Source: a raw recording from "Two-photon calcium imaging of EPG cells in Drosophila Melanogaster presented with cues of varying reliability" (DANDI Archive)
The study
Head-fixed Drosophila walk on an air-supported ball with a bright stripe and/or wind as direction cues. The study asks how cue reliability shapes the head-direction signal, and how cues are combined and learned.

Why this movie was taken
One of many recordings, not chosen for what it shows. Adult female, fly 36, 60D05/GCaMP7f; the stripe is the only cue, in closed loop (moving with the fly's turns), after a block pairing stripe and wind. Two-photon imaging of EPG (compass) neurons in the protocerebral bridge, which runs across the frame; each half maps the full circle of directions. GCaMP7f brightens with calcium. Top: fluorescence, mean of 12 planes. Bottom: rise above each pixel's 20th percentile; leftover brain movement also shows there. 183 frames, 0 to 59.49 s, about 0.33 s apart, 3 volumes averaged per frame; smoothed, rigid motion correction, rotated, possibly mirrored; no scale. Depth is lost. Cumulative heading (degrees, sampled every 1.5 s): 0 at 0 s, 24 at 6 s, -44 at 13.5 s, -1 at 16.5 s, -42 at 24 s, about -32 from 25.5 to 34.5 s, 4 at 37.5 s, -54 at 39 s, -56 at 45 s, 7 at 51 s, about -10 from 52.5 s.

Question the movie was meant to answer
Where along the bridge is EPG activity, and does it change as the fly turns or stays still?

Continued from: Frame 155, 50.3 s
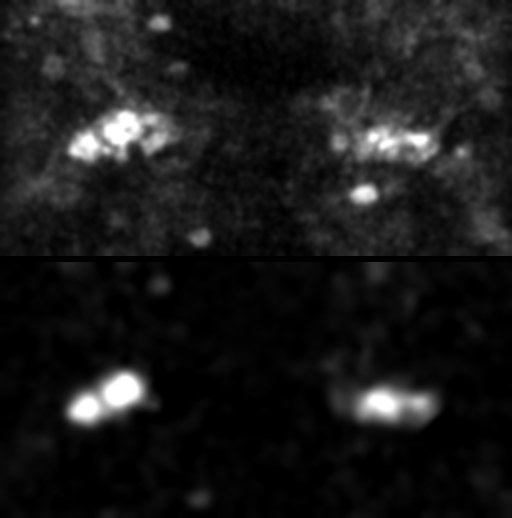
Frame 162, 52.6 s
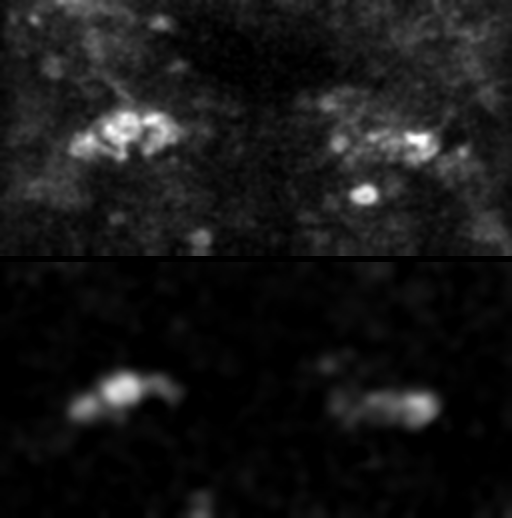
The compass bump edges slightly farther in the positive-turn direction, then steps partway back and fades as the fly's heading settles. After a brief matched setback at 50.7 s, the first half's outer glomerulus climbs until it rivals the middle one at 51.6 s, while the other half's activity leans toward the midline. By 52.0 s the outer glomerulus has dropped and its inner one returns. In the other half the midline-side glomerulus falls, and its neighbour on the side away from the midline rises to become the peak by 52.3 s; the outermost glomerulus stays silent. Spots outside the bridge also change at 51.6 s, so the brain moved, but that would not produce the opposite gains and losses that follow.

Heading falls from 7 degrees at 51 s to -11 by 52.5 s, so a small negative turn probably drove this step of less than a glomerulus. EPG calcium then declines in both halves with little further shift. As near -32 and -38 degrees, the weakening probably reflects lost movement drive, with slow calcium clearance broadening the profile.

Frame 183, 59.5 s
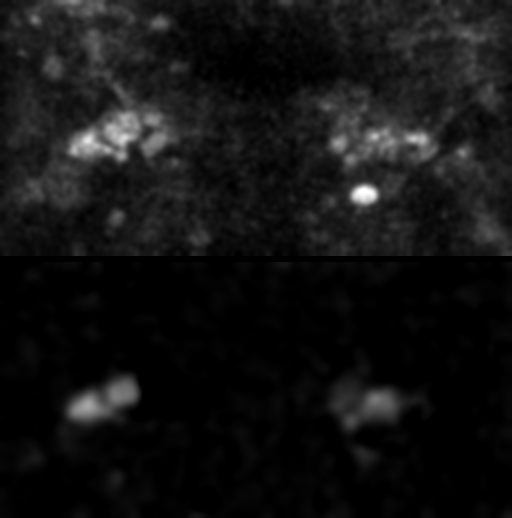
The compass bump stays weak while the fly holds its heading near -10 degrees, but still drifts by less than a glomerulus. EPG calcium falls in both halves by 53.6 s. By 54.9 s the first half's outer glomerulus has risen to match the middle one as the inner one empties, and the other half's peak moves one glomerulus nearer the midline. That rise rules out clearing calcium alone. The drift runs in the same direction as the one near -32 degrees and leaves the bump slightly beyond where it stood at heading 7, so the 17-degree negative turn is no longer visible in its position. A weak bump may be loosely held; a correction by the stripe or a brief turn between samples remains possible.

Activity bottoms out around 56.9 s, then recovers by 59.5 s in the same glomeruli with no net heading change. The bump therefore kept its place through low calcium, though with the stripe in view stored activity and visual input can't be told apart. Leg movement or arousal may have restored its gain. Across the recording, turns move the paired bump, while stillness weakens it without fixing it perfectly in place.

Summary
EPG neurons hold head direction as one calcium bump, copied into both halves of the protocerebral bridge. From other work, recurrent excitation and broad inhibition maintain it, turning signals push it (PMC5440168), and visual input anchors it. Here both copies slid together throughout. Negative turns took activity toward the midline in one half and away from it in the other; positive turns reversed this. The bump jittered early, jumped to negative-heading glomeruli by 11.8 s as heading fell from 2 to -34 degrees, returned by 16.3 s, and swung repeatedly until about 24 s. While heading stayed near -32 degrees (25.5 to 34.5 s), it weakened, drifted and nearly vanished, then recovered strongly by 36.3 s. It slid back toward heading-zero glomeruli by 37.9 s and jumped away by 39.2 s as heading reached -54 degrees. It dimmed by 43.5 s, with heading eased to -38, recovered by 44.8 s during a turn to -56, and swept back to its heading-zero glomeruli by about 48 s. Near heading -10 degrees it weakened again, reaching a minimum around 56.9 s, then partly recovered by 59.5 s.

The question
The movie answers this largely. EPG activity sits in one patch of about two to four glomeruli per half, while the bridge nearest the midline stays mostly quiet. Both patches move the same way during turns: compare 37.6 s (heading about 4 degrees) with 39.2 s (-54), and 45.1 s (-56) with 48 s (0). Changes in heading and bump position from one sample to the next agree closely (correlation about 0.9), but the match of absolute heading to position is looser (about 0.8) and wanders by more than a glomerulus. At steady heading the bump weakens (30.4, 43.5, 56.9 s) and can drift by up to about a glomerulus (25.5 to 29.1, 42 to 43.5, 53.6 to 54.9 s). Heading every 1.5 s misses brief turns, and steady heading doesn't prove a motionless fly. The stripe's contribution can't be separated from self-motion.

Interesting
1. Bump strength and position seem separable. Calcium fell by 43.5 s and again at 56.9 s, then recovered in much the same glomeruli. Calcium is higher when the fly turns faster, here and in two other recordings, one from this fly, in line with published work (PMC9729112). Movement or arousal may set gain while weak activity preserves position. I'm moderately confident; leg tracking with faster imaging, in light and darkness, would test it.

2. The weak bump drifted in the positive-turn direction near -32 and -10 degrees, but the opposite way near -38. In this fly's wind-alone recording a weak bump also drifted at steady heading, so a stripe-specific correction is less likely than loose anchoring. Two of the drifts ran toward glomeruli with bright resting fluorescence, which could bias a weak signal. My confidence is low, with few events and sparse heading. Comparing pauses across many headings and flies, before and after pairing, would separate these.

3. A compact body near the first half follows that half's innermost main glomerulus as if slowed by about 2.4 s (correlation 0.97), and carries a thread toward the bridge. The same body tracks the same glomerulus in this fly's wind-alone recording. It is probably the cell body of a tuned EPG neuron with slow calcium clearance. I'm fairly confident of the tuning and moderately of the neurite; brain movement adds only brief dips (45.1, 46.7 s). Plane-resolved imaging with a calcium-insensitive label and tracing would test it.

